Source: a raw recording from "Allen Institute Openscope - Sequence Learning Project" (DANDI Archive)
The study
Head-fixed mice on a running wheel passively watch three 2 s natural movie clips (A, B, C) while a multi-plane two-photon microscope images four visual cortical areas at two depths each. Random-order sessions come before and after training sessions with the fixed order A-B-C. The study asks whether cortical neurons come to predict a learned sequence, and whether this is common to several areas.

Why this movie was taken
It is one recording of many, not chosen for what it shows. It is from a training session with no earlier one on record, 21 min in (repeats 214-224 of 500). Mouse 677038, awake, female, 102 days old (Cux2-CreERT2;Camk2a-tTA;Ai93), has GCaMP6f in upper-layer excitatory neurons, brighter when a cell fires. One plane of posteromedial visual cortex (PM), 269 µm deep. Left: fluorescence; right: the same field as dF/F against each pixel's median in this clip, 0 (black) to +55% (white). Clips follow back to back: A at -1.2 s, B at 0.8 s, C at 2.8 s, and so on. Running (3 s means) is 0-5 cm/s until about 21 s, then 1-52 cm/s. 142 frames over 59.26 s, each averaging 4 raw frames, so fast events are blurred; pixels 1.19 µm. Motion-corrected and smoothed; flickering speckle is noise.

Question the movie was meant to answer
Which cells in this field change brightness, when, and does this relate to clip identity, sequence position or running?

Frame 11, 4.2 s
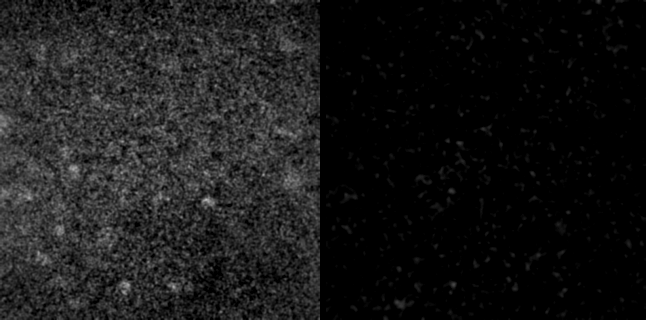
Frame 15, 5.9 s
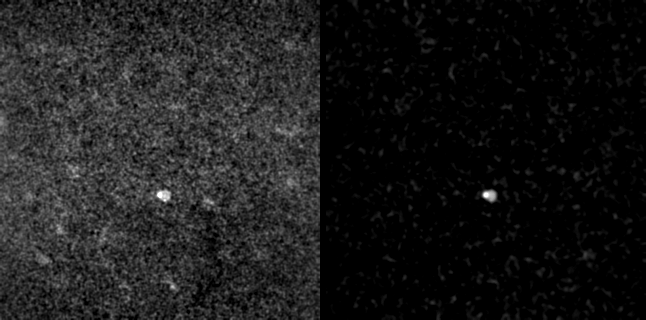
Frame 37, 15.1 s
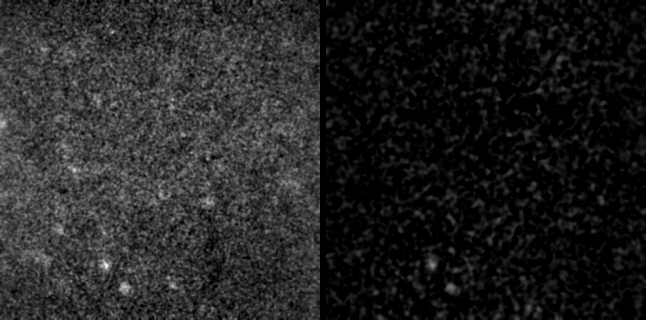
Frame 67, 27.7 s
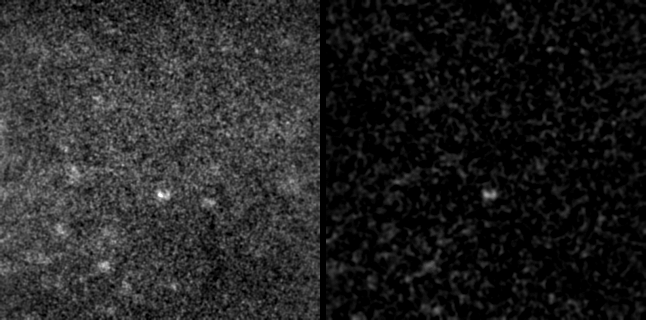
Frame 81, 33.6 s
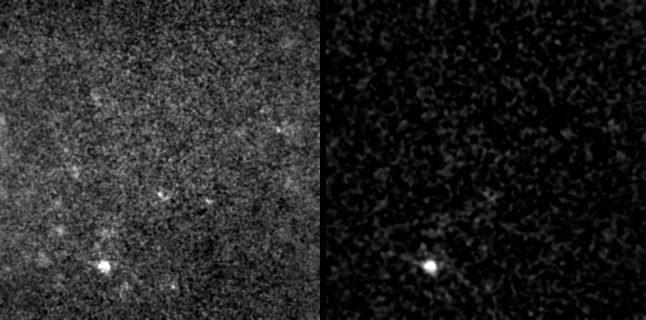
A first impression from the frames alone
Neuron locked to 1.1-1.4 s into clip C, with stable delay and variable size. The frames show rises at 10.1, 21.9, 28.2, 34.0, 39.9, 52.1 and 58.0 s, seven of ten C presentations, with a faint one at 3.8 s. The delay stays nearly fixed while size varies from about 13 to 42%, and the response occurs both near rest and during running. At 52.1 s the signal is a ring with a dark centre, as expected for cytosolic indicator in a real soma. The field background is low at this phase of C, so the field-wide brightening cannot create the rise. According to the notes, a matching cell in the random-order session fired at the same delay whatever came before. Inference: one feature late in C drives it and a separate, fast-varying process sets gain, so sequence prediction is not needed.

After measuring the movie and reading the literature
Visual neuron fires at one moment of clip
One neuron in a mouse's visual cortex lit up about 1.25 seconds into the same short film clip on 8 of 10 showings; it already did so on 7 of 7 showings ten days earlier, before the clips were taught as a sequence.

What cannot be tested here comes first: no movie omits or replaces C after training, and no stimulus frames were available. So neither an added predictive component nor the driving feature can be judged.

The observation holds. A soma up and left of the central neuron brightens on 8 of 10 showings of clip C, seven clearly (12-35%) and one weakly (8%); showings at 14.8 and 44.8 s are misses. No A or B frame exceeds 4 SD. Phase shuffling never reproduces the effect, and among 484 field positions this cell has the largest. Background subtraction, a ring-shaped soma and an unrelated focus index argue against artefact. The signal comes from the unsubtracted panel; frame averaging only blurs it. The delay is 1.25 s, SD 0.12 s, no tighter than the 0.42 s frame interval allows.

The decisive control is the random-order session ten days earlier. The mapped position lies 1 px from one of only three C-responsive cells in that field. It fires on 7 of 7 scorable C showings at 37-68%, with A, B, C or grey before, in a resting mouse. Its delay agrees in two of three windows. One A showing gave 12.9% and one B showing 7.8%, so selectivity is strong, not absolute. The response predates training and does not need the sequence. That part of the interpretation is supported for this one cell.

The gain claim is undecided. Size varies more in the weaker session, as spike-count noise would give, though this leans on one large response. Against a pure noise account, size rises with the mean activity of twelve other cells on the same showings (rho=0.72, p=0.019; exploratory, n=10). Running does not explain it.

On the second training day only 1 of 10 showings exceeds 3 SD, with a small average response at the same phase. Focal plane may explain the decline from the random session (soma patch correlation 0.54) but less readily the later one (0.94). The mouse ran continuously that day; of four other C-responsive cells two rose and two fell. Running, drift and familiarity cannot be separated.

The nearest known result describes this pattern in V1: movie episodes stable in time and unstable in gain (PMC8397750); also PMC8397766. Movie-segment tuning is common in visual areas including AM-PM (PMC10619982). What is left is one PM example whose phase survives clip reordering: a useful control against prediction claims, of modest interest.

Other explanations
1. Learned prediction or time since A as main cause. Against: present on 7 of 7 showings before training, with varied preceding clips. For: nothing measured. 0.03. An added predictive component after training is untested.

2. Size set by a shared gain (close to the reader's claim) or by spike-count noise. For gain: size rises with the mean activity of 12 other cells on the same C showings (rho=0.72, p=0.019, n=10). This was exploratory, with hand-picked cells; individual rhos run from -0.35 to 0.73. For count noise: CV is higher in the weaker session (0.79 against 0.29, noise removed; bootstrap 0.019 for no difference), but this leans on one large response (0.59 without it) and plane differs. Running does not explain size (rho=0.21, p=0.56). Shared gain contributes: 0.5; count noise contributes: 0.7. Not exclusive.

3. Motion, focus or neuropil artefact. Against: annulus subtraction, ring-shaped soma, focus index. 0.03.

4. Fall from about 50% to 14% to 2% across sessions. Focal plane likely for the first step (soma patch correlation 0.54), less so for the second (0.94). Continuous running, drift and familiarity are all open for the second.

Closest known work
Nearest: PMC8397750 (Xia et al. 2021; passages opened). Mouse V1 layer 2/3 responses to repeated natural movies are sparse episodes, precise in time across weeks but unstable in gain. Same: fixed phase, variable size. Differs: V1, one movie, no reordering of clips. Left as new: one PM example, with phase kept when preceding clips change.
PMC8397766 (Marks and Goard 2021; passages opened): movie response events change amplitude in both directions across sessions; higher visual areas left for future work.
PMC10619982 (movie-fields, eLife 2023; passages opened): 97% of thalamo-cortical visual neurons (LGN, V1, AM-PM pooled) are tuned to movie segments; tuning survives immobility. Differs: not calcium imaging, no clip reordering.
PMC10684504 (repeated passive gratings; abstract only): possible relation to the weak second-day response.

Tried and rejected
- Running as the source of size: no significant correlation; three showings at rest at the start gave 5.7, 8.4 and 1.4 %·s, later ones 0.7-26.7. Too few to test.
- Focus drift within the movie: no relation. Trend over the minute: none (rho=0.18, p=0.63).
- My first view, that count noise makes a gain process unnecessary: weakened by the covariation in a check.
- Centroid in a 0.4-2.2 s window: biased to its centre at 1.3 s, replaced by suprathreshold frames.
- Automatic screen: found this cell in the random session but not in the main movie, where the direct test is decisive; so its negatives mean nothing.
- Second-day timing: only 2 showings had suprathreshold frames, with centroids 0.97 and 1.16 or 1.71 s depending on window; too few for a delay.

